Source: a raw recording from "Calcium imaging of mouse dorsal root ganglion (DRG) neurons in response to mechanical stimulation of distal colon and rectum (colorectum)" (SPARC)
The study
The authors image whole DRGs ex vivo, still connected to the mouse colorectum, to characterise how colorectal sensory neurons respond to mechanical and chemical stimuli and where they lie across thoracolumbar and lumbosacral ganglia.

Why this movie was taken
One of many routine recordings, not chosen for what it shows and possibly uneventful. L6 DRG, female, 16.7 weeks, saline group. The file name indicates mucosal shear (fluid flow along the colorectal lining; 20-30 ml/min in the general protocol); onset is not recorded. VGLUT2 sensory neurons express GCaMP6f (brighter when calcium rises); only a small share of a ganglion's neurons serve the colon. Widefield. Top: fluorescence, reduced in size. Bottom: same field, aligned, each spot's rise over baseline relative to its surroundings (black none, white 5%), lightly smoothed in space and time; whole-field changes are hidden, and focus shifts, movement or debris can light it up; rings or crescents there when tissue shifts are probably dust. 175 frames, one in 12 of 2100, so brief events can be missed; 0 to about 35 s, timed from this mouse's other recordings. Scale not recorded.

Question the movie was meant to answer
Do any neurons in this ganglion change their calcium signal during the recording with mucosal shear, and if so which, when and for how long?

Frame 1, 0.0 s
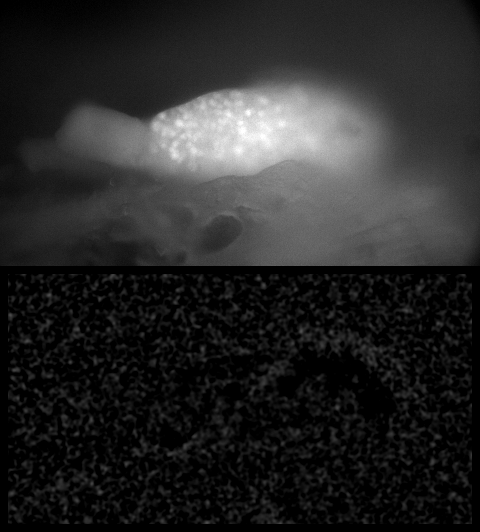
The L6 ganglion houses the cell bodies of sensory neurons, each sending one axon branch to the periphery and another to the spinal cord. Here the VGLUT2 neurons, mostly glutamatergic afferents, appear as a packed cluster of round somata at one end of the ganglion; the other end is blurred, probably because its curved surface lies out of focus, so responses there would be hard to assign to single cells. The paler, cell-free trunk joined to the cluster is probably a root or nerve carrying their axons.

Fluid shear along the colorectal lining should deform mucosal endings, open mechanosensitive channels and, if threshold is reached, send spikes along the pelvic nerve. In other DRG work, spikes invading the soma open voltage-gated calcium channels, so GCaMP6f brightens quickly; in this type of preparation it usually returns to baseline within 1 to 2 s, and signals add up when spikes come faster than about one every 2 s (PMC6513768). Colorectal afferents are a minority even in L6, so only a few scattered somata would be expected to respond.

For now the neurons appear to be at rest. Somata differ in steady brightness, which may reflect GCaMP6f expression, depth or resting calcium rather than firing, and no soma-sized spot rises above the speckle in the change map. The faint bands following the ganglion's contour are too weak and broad to be read as neuronal activity.

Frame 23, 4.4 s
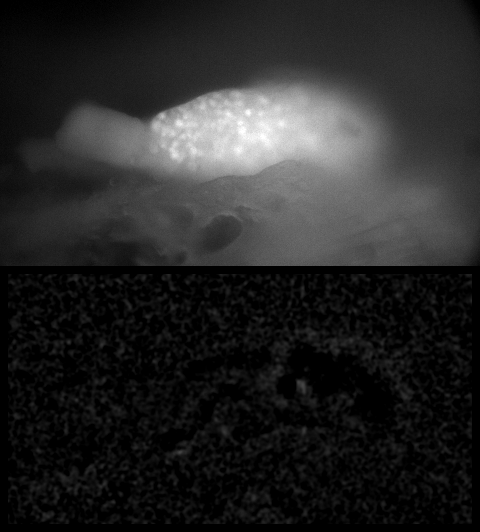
One place in the ganglion may be starting to change, but no neuron can yet be said to have fired. Just beyond the sharply focused somata, where the ganglion begins to blur, a small patch is faintly suggested within the first second, is clearest at 3 to 4 s and is still present at 4.4 s, roughly 1.5% above its surroundings. The fluorescence itself rises there by only about 1%.

The ganglion is essentially motionless over this time, so a tissue shift is an unlikely cause. A soma slightly below focus could produce the patch if low-rate spiking let calcium accumulate faster than it was cleared; scattered light would dilute its GCaMP6f rise. But a spike burst usually gives a steeper onset, and this patch is narrow, sharp on one side and borders a darker area already present at the start, so part of its shape may come from how the map subtracts its surroundings. I would call it a weak candidate.

The focused somata remain at rest, so any shear so far has not visibly recruited them. A rounded rise that later decays would favour a neuron.

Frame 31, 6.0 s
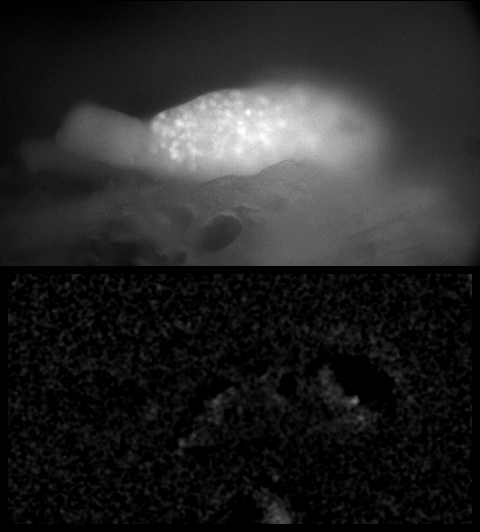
The first neurons are probably switching on just as the ganglion and the tissue beneath it begin to shift. Two touching somata inside the focused cluster, at the end of a diagonal band, brighten by about 2 to 3% between 5.6 and 6.0 s, several times their earlier fluctuation. In the map they are still hidden in movement signal, which rose within about 0.2 s along the band, in the blurred end and in the tissue outside the ganglion, where no VGLUT2 cell bodies should lie. The brightest point borders a dark smudge in the blurred end, where a small shift would unbalance the signal, so I would not read it as a cell.

The timing is informative. In this mouse's shear recording at another depth and its distension recording at this depth, neurons also switch on between about 5 and 6 s, so the stimulus probably begins shortly before now and both excites afferents and tugs the preparation. That is an inference, since no onset was recorded.

The earlier patch faded from about 4.6 s and was almost gone by 5.4 s, before any shift. GCaMP6f could decay that fast, so a weakly active, out-of-focus neuron remains possible, though it never became rounded.

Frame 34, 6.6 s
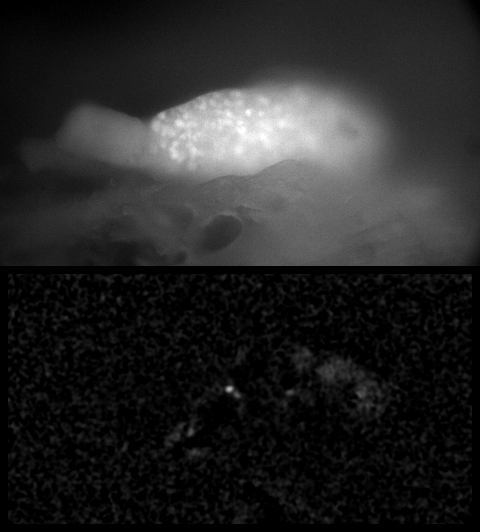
Two touching neurons in the focused cluster are now responding, and another pair is starting. At the end of the diagonal band, the brighter soma has gained about 6% and its dimmer neighbour about 5% within 0.8 s, as expected when a spike burst lets calcium in and raises GCaMP6f. They stand out as a compact spot with a weaker one against it, while most of the band fades. At the edge of the focused cluster, where the ganglion begins to blur, a further spot is faint in the map, but its fluorescence has already climbed about 3% since 6.2 s.

The ganglion is still moving: the signal outside it was nearly gone by 6.6 s, and the blurred end had brightened broadly where it was dark before. However, the shifts are under half a pixel, and the brightness gradients across these somata would turn that into a change of 1% or less. Displacement therefore cannot explain rises of this size, although it probably does explain the streaks near the cluster's lower edge. Calcium entry during spiking is the better reading for both pairs.

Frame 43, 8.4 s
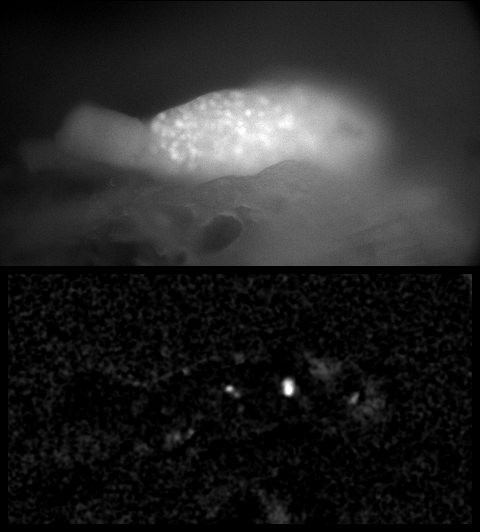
The neurons at the edge of the focused cluster have joined in strongly. The spot there began rising at about 6.2 s, was halfway by 6.8 to 7.0 s and has levelled off at about 8 to 10% since 7.6 s, well above the map's 5% ceiling. It is long enough to be two touching somata, a larger one and a smaller one, rising together. Spike trains probably opened voltage-gated calcium channels, and because GCaMP6f in DRG somata usually recovers within 1 to 2 s of a spike (PMC6513768), the plateau points to continued firing.

The inner pair at the end of the diagonal band also holds. Its brighter soma peaked near 8% at 7.2 s and has eased to about 6%, while its neighbour stays near 5%, so the two need not be firing alike. A small spot near the cluster's upper edge shows a weak rise of about 3%, which the steep brightness edge there and a shift could partly produce.

The same places brighten in this mouse's distension recording, where the inner pair and the smaller edge soma rise several seconds before the ganglion makes its large shift. That argues against displacement and suggests these afferents serve the colorectum. Sparse recruitment fits shear-sensitive neurons, but with no recorded flow onset spontaneous firing or nerve tugging remains possible.

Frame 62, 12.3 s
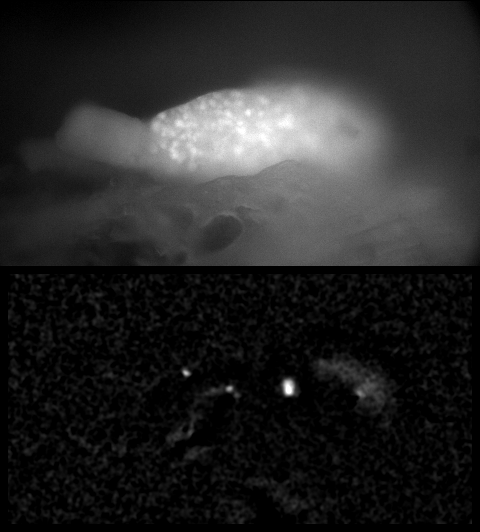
The larger edge soma is holding its calcium high about 5 s after it switched on, near 9%, while its smaller neighbour begins to slip. The smaller soma was at about 8.7% at 10.5 s and is near 7% by 12.3 s. Sustained spiking in the first and slowing spikes in the second would explain the difference, since a shift of the tissue should have moved both together.

Meanwhile the ganglion rocks back and forth. The crescent in the blurred end, the diagonal band and the signal outside the ganglion wax and wane about every 2 s at first, then about once a second from roughly 11 s. The regular beat may be pulsing flow or a perfusion pump, which is a guess. The somata do not follow it.

The inner pair persists at about 6% and 4 to 5%, even when the band beside it fades, as two modestly active neurons would.

The soma near the cluster's upper edge has become a clear responder. It reaches about 5% at 8.9 s, drops to 2% at 10.1 s and climbs in further steps to 7% by 12.3 s. These swings exceed what a sub-pixel shift could make there, so intermittent bursts on a rising background of calcium are the likeliest cause.

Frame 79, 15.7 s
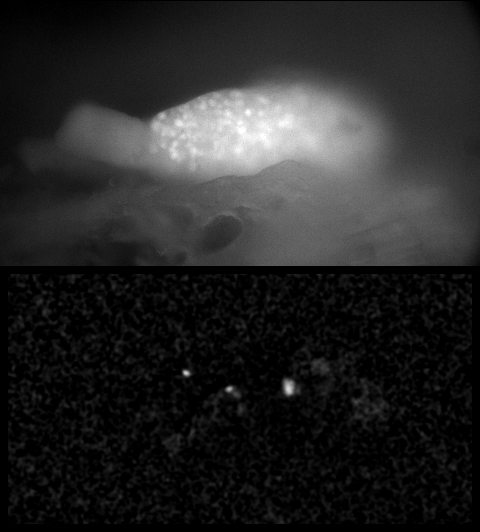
The two touching edge neurons are now parting company. The smaller soma falls in steps, from about 7% at 12.3 s to 5% at 12.9 s, up slightly at 13.7 s, then to 4% at 14.5 s and back near 5% by 15.7 s. The larger one stays near 9% until 14.5 s and only then eases to under 8%. Two neighbours losing calcium at different times are better explained by separate, slowing spike trains than by a refocus of one cell. Because GCaMP6f in DRG somata usually recovers within 1 to 2 s (PMC6513768), such slow declines probably follow firing that is tapering off, as in adapting afferents, with small rebounds when spikes return.

The once-a-second rocking of the ganglion continues, seen as the crescent and the outside signal alternating. It does not set the somas' time courses.

The upper-edge soma fires more strongly but remains intermittent: it peaks near 8% around 13.3 s, falls to 5% at 14.1 s and reaches about 9% at 15.3 s. The inner pair stays near 6% and 4 to 5%, as neurons firing at a low, steady rate would.

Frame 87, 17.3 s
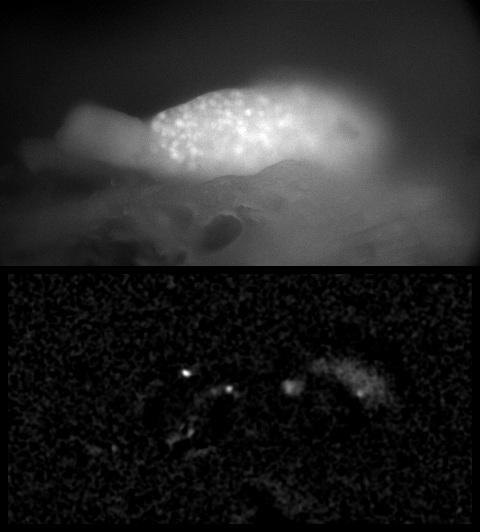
The edge pair keeps losing calcium while the soma near the cluster's upper edge gains it, so these neurons follow separate firing patterns. The larger edge soma eases from about 7.6% at 15.7 s to 6% at 16.9 s and then steadies near 7%. The smaller one holds until about 16.5 s and then halves to under 3% by 17.3 s. The fall proceeds both when the movement signal in the blurred end is weak (16.7 s) and when it is strong (17.3 s), which supports real decay, probably from slowing spikes and calcium clearance.

From 16.3 s a fainter lobe appears on the blurred side of the larger soma, where the early patch was seen before the response. Its fluorescence gains about 1%, so it could be a weakly active third neighbour below focus, though the map's subtraction could also let it show as the bright pair dims.

The upper-edge soma dips to 6% at 16.1 s, then climbs to nearly 10% and is the map's brightest spot by 17.1 s. Movement was comparably strong at 16.3 and 17.3 s, yet the soma was dim then and bright now, as expected of a neuron firing another burst. The inner pair barely changes. The point inside the returning crescent sits near the dark smudge and is more likely movement or dust.

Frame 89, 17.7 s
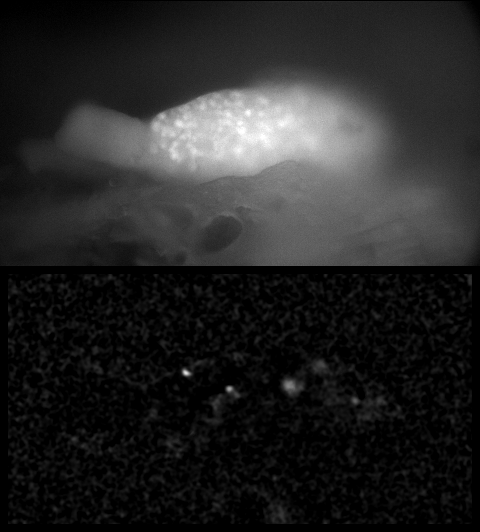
The tissue shifted back within about 0.4 s, and the active somata outlasted it, which fits neurons rather than displaced tissue. The crescent in the blurred end was still broad at 17.5 s and had mostly broken up by 17.7 s, while the streaks near the cluster's lower edge also weakened.

The two edge neurons behave differently over this brief interval. The larger soma holds near 7%, so its decline has paused, while the smaller one continues down from about 2.7% to 2.0%. A refocus should have moved both the same way; steady firing in one and fading calcium in the other is the simpler explanation. The fainter lobe persists but merges with the larger soma's outline, so it remains unresolved.

The upper-edge soma falls from its peak near 10% to about 8%, as after a burst, but stays compact and bright. The inner pair stays in place near 6% and 4.5%, with faint band signal still touching it. The point in the crescent changed position and faded, as dust or a shifting edge would. A faint patch left at the crescent's near end could be residual movement.

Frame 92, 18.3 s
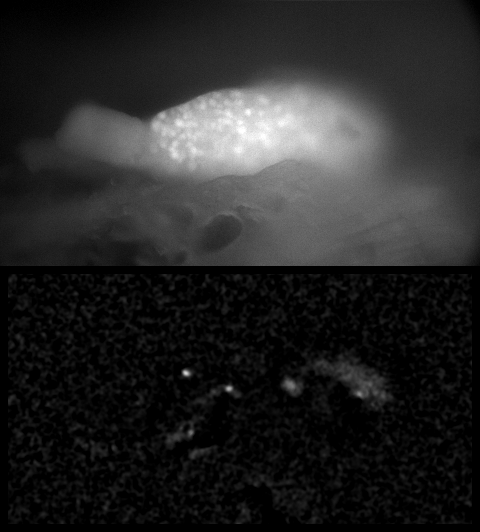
The smaller edge neuron has nearly returned to its starting calcium while the larger one beside it stays active. The smaller soma slides from about 2% to just over 1% by 18.3 s, probably because its spikes have stopped and calcium is being cleared. The larger soma holds near 7%, so the spot now looks round rather than elongated, as one firing cell next to a quiet one would.

The ganglion shifted again after a pause of only a few tenths of a second: the crescent in the blurred end was nearly absent at 17.9 s, returned by 18.1 s and strengthened by 18.3 s, together with the diagonal band and streaks along the cluster's lower edge. This continues a rhythm of about one cycle per second, which could be pulsing flow or a perfusion pump acting on the preparation, but that is a guess. The point inside the crescent reappeared beside the dark smudge, as dust or a shifting edge would.

The upper-edge soma fluctuates around 7 to 8%, consistent with continued intermittent firing. The inner pair persists near 6% and 4%. No additional neuron clearly joins in.

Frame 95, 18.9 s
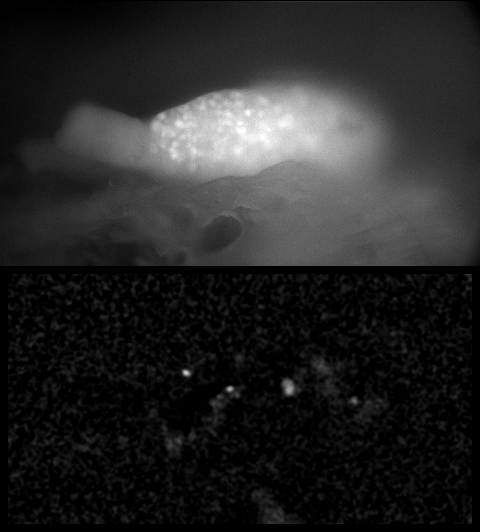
The smaller edge neuron has probably started to fire again. Its soma rises from just over 1% at 18.3 s to about 4% at 18.9 s, while the larger soma touching it stays flat at 7%. New spikes reopening voltage-gated calcium channels would produce such a quick rise in one cell. The spot brightens and becomes elongated again as a result.

The ganglion shifted back over the same time: the crescent in the blurred end was still broad at 18.5 s, weakened by 18.7 s and was mostly broken up by 18.9 s, while signal outside the ganglion returned. Similar shifts in the preceding seconds left the smaller soma falling, and the larger soma does not respond now, so tissue position is an unlikely cause.

The inner pair stood almost alone at 18.7 s, when the band touching it had nearly vanished, and kept its level near 5.5% and 4.4%, as active neurons would; the band was back by 18.9 s. The upper-edge soma stays near 8%. The point near the dark smudge almost vanished and reappeared slightly displaced, again like dust or a moving edge.

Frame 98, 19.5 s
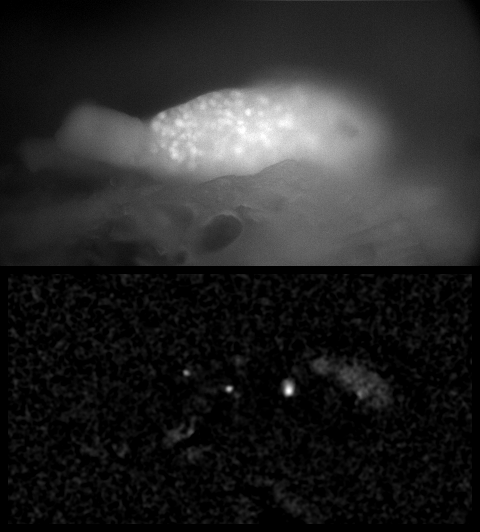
The smaller edge neuron is in a second bout of firing, and the larger one beside it is not. The smaller soma brightened progressively from about 4% at 18.9 s to 6.5% at 19.5 s, while the larger soma stays near 7%. The rise is therefore confined to one half of the elongated spot, as expected of two touching neurons with separate spike trains. It continues while the crescent in the blurred end comes back strongly, just as it began while the crescent was fading, so tissue position does not explain it. New spikes are letting calcium in faster than the soma clears it.

The upper-edge soma dims from about 7.5% to 5.6% between 18.9 and 19.5 s. A pause in its intermittent firing is the likeliest reason, since GCaMP6f can fall this much in well under a second or two, although the fall coincides with the shift. The inner pair stays at about 6% and 4% after the band touching it has almost gone, as two active neurons would.

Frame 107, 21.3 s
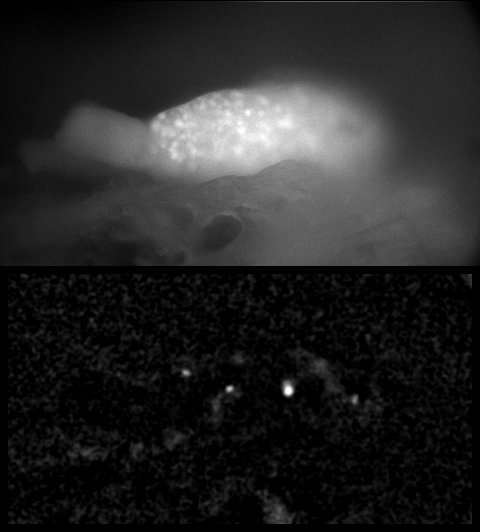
The smaller edge neuron is holding its calcium high through its second bout, about two seconds after the renewed rise began. Its soma has been above 8% since about 20.1 s, close to its first peak and beyond the map's ceiling, while the larger soma beside it stays flat near 7%. The crescent in the blurred end first holds strong, weakens from about 20.5 s and narrows to a thin arc by 21.3 s, and neither soma follows it. Renewed, continuing spiking in the smaller neuron and steady firing in the larger one explain this better than a refocus.

The inner pair also stays active, with its brighter soma near 7% and its neighbour between 3 and 4%. The upper-edge soma sinks to about 3% around 20.5 s, where the map loses it, and is back near 6% by 21.3 s. The tissue shifts as it returns, but the neighbouring margin changes by well under 1%, so another pause and burst is more likely. The point beside the dark smudge reappears with the shift, again suggesting dust or a moving edge.

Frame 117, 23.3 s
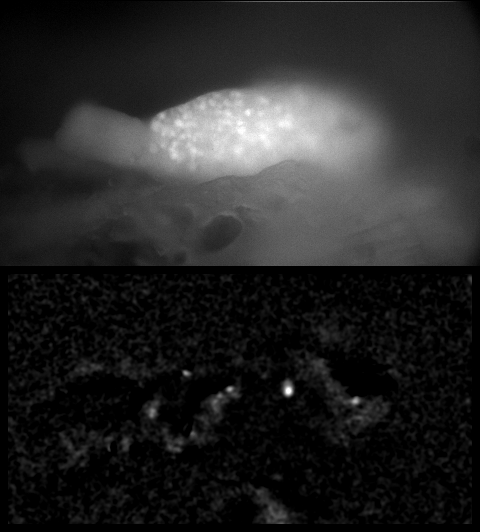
The two edge neurons keep their calcium high while the ganglion moves into a more lasting displacement. The smaller soma, nearly four seconds into its second bout, sits at 8 to 9% and eases slightly to just under 8% by 23.3 s; the larger one varies only between about 6 and 7%. Continued spiking probably balances calcium clearance in both.

The tissue moved again by 21.7 s, as the crescent and diagonal band broadened together, and it has mostly stayed there instead of rocking once a second. A patch on the trunk side of the cluster appeared with them and joined an arc along the clustered somata; it follows the displacement, so I would not count it as a new neuron.

The upper-edge soma fades to about 3% by 22.5 s and returns to 6% by 23.3 s. The return is loosely in step with signal outside the ganglion, but the swing is several times larger than the change at nearby points on the margin, so intermittent spikes remain the better explanation. The inner pair holds near 5.5% and 4% as the band broadens against it.

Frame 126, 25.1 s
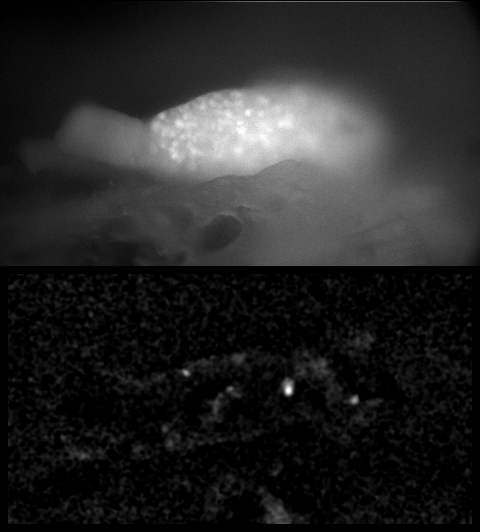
The smaller edge neuron holds its second bout until about 24.5 s and then begins to lose calcium. Its soma falls from about 8% to 6.5% by 25.1 s, as its spikes slow and calcium is cleared. The larger soma beside it stays just above 7%, so the dimmer half of the spot looks clearer by comparison. The ganglion shifts slightly between 24.5 and 24.9 s, but a refocus should not have lowered one soma and spared the other.

The upper-edge soma keeps flickering: it drops to 3 to 4% around 24.1 s, nearly lost in the map, then returns to about 6% by 24.9 s. An arc along the ganglion's upper margin appears at the same time, so the shift may add a little, yet points along that arc gain less than 1%. Intermittent firing is therefore still the likeliest cause.

In the inner pair, the brighter soma dips from about 5% to under 4% at 24.9 s as the band beside it thins, while its neighbour holds at 4 to 5%. Slowing spikes in one of the two would do this. The trunk-side patch faded in the same shift, as displaced tissue would.

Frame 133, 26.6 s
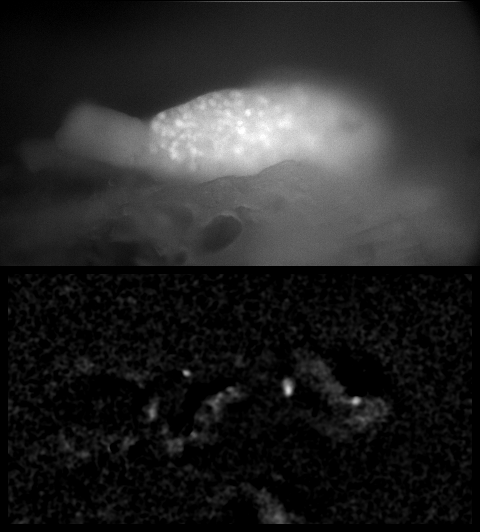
The smaller edge neuron comes down from its second bout and then recovers a little, while the larger one stays level. The smaller soma falls from about 6.5% at 25.1 s to just over 4% by 25.7 to 26.1 s, before the crescent and diagonal band broaden. That order favours slowing spikes and calcium clearance over displacement. By 26.6 s it is back near 6%. The larger soma stays just above 7% throughout, so the rebound is probably a few more spikes in the smaller cell, the start of a weak third bout, rather than a refocus of both.

The upper-edge soma dips to 5% and returns to above 6% by 26.6 s, while the arc along the ganglion's upper margin fades. The arc therefore does not explain it, and intermittent firing does. In the inner pair, the brighter soma recovers to above 5% at 25.7 s, then drops to about 3.5% by 26.6 s as the strengthening band merges with it, while its neighbour holds near 4.5%. The trunk-side patch reappears in the same shift, again favouring displaced tissue over a newly recruited neuron.

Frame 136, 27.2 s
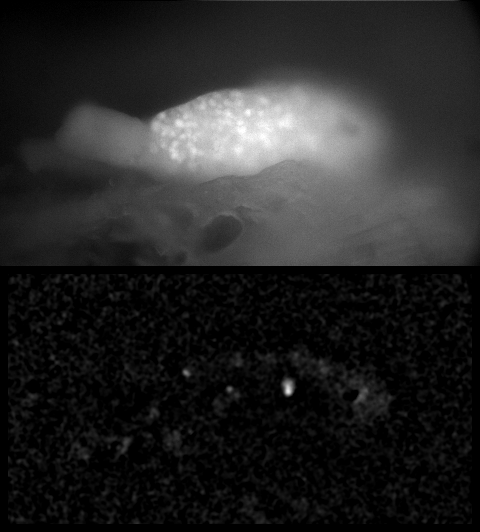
The smaller edge neuron is in a weak third bout while the ganglion shifts back. Its soma has risen from just over 4% at 26.1 s to above 6% by 27.2 s, although the crescent, the diagonal band and the signal outside the ganglion all weakened sharply by 27.0 s. The larger soma beside it stays just above 7%, so the gain is unlikely to be a refocus of the pair. A short run of spikes, fewer than in the earlier bouts, would let in this much calcium.

As the band disappears, the inner pair is left as a compact, faint spot at the same position, with both somata still about 4% above their starting level. They survive the loss of the movement signal, as separate, weakly active neurons should. The upper-edge soma dims modestly from above 6% to 5%. The trunk-side patch fades with the shift, and the point in the crescent gives way to a dark gap with a bright rim, as the moving smudge or dust would produce.

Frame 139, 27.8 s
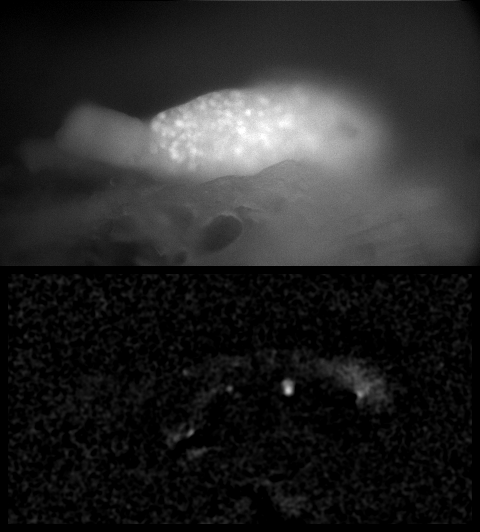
The weak third bout in the smaller edge neuron is already ending. Its soma falls from above 6% to about 5% by 27.8 s, while the larger one eases only from 7.4% to 7.1%. Slowing spikes and calcium clearance explain the difference between them better than the tissue does. The ganglion did shift again by 27.4 s, as the crescent, diagonal band and streaks along the cluster's lower edge returned together, so a small refocus may contribute.

The upper-edge soma fades steadily from 5% to about 3% and is almost lost in the map by 27.8 s. At 26.1 to 26.6 s it recovered as the crescent was broad; now it fades as the crescent broadens. That inconsistency fits a neuron whose firing is not set by the tissue.

The inner pair keeps its position at about 3.7% each as the band's end reaches it again, so both neurons are still raised but below their earlier levels. The point beside the dark smudge returns with the shift, again as dust or a moving edge would.

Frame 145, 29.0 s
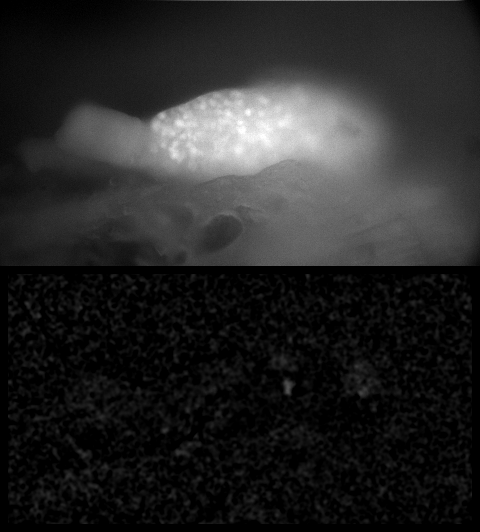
All the active neurons are now losing calcium together, so the drive to them has probably ended. Between 27.8 and 29.0 s the smaller edge soma falls from about 5% to 3%, the larger one from 7% to 6%, the brighter inner soma from about 4% to 2%, its neighbour from about 3.6% to 3%, and the upper-edge soma from about 3% to 2.5%. The map hides most of this, because its baseline lies above the starting level of these somata, so spots that look lost are still raised.

The tissue settles over the same second: the diagonal band and lower-edge streaks are largely gone by 28.4 s and the crescent keeps shrinking. If flow has stopped, the endings would no longer be deformed, spikes would cease and the tug on the preparation would go, which would link the two. In this mouse's shear recording at another depth, neurons also fall at about 27 to 28 s, which supports a stimulus ending near then, though none was recorded. Returning tissue could account for a small part of the drop, but its size and its difference between touching somata favour calcium clearance.

A faint patch beside the larger soma is too diffuse to call a new neuron.

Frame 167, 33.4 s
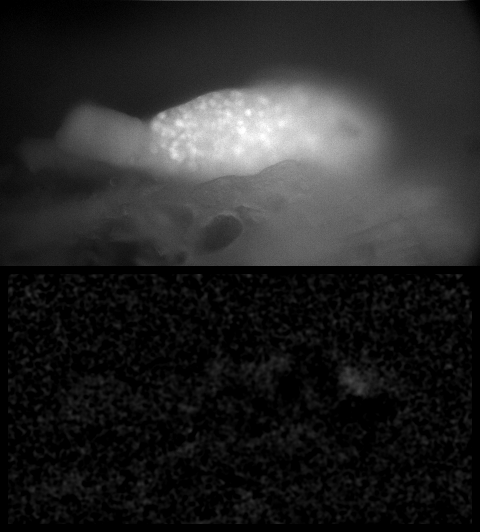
The larger edge neuron is still clearing calcium, while most of the others are back near rest. Its soma drops from about 6% at 29.0 s to 5% by 30.2 s and 3.6% by 33.4 s, so it remains raised although the map, with its higher baseline, shows it as dark from about 31 s. The smaller soma beside it has returned to within 0.5% of its start, as have the brighter inner soma and the upper-edge soma to within 1%; the dimmer inner neighbour stays near 2.5%. A tail of several seconds is much slower than the usual 1 to 2 s recovery of GCaMP6f in DRG somata (PMC6513768), so the two raised cells may still be firing slowly or clearing a large calcium load.

A further neuron beside the pair fired briefly. A compact spot emerged at 30.2 s, peaked about 2% above its start at 30.8 s and had faded by 31.8 s. The ganglion was nearly still then, so displacement is unlikely, and the quick rise and fall of about a second each are what a short spike burst would give.

The blurred end brightens by 33.4 s as a broad patch against a darkened area near the smudge, as slow settling of tissue or dust would produce.

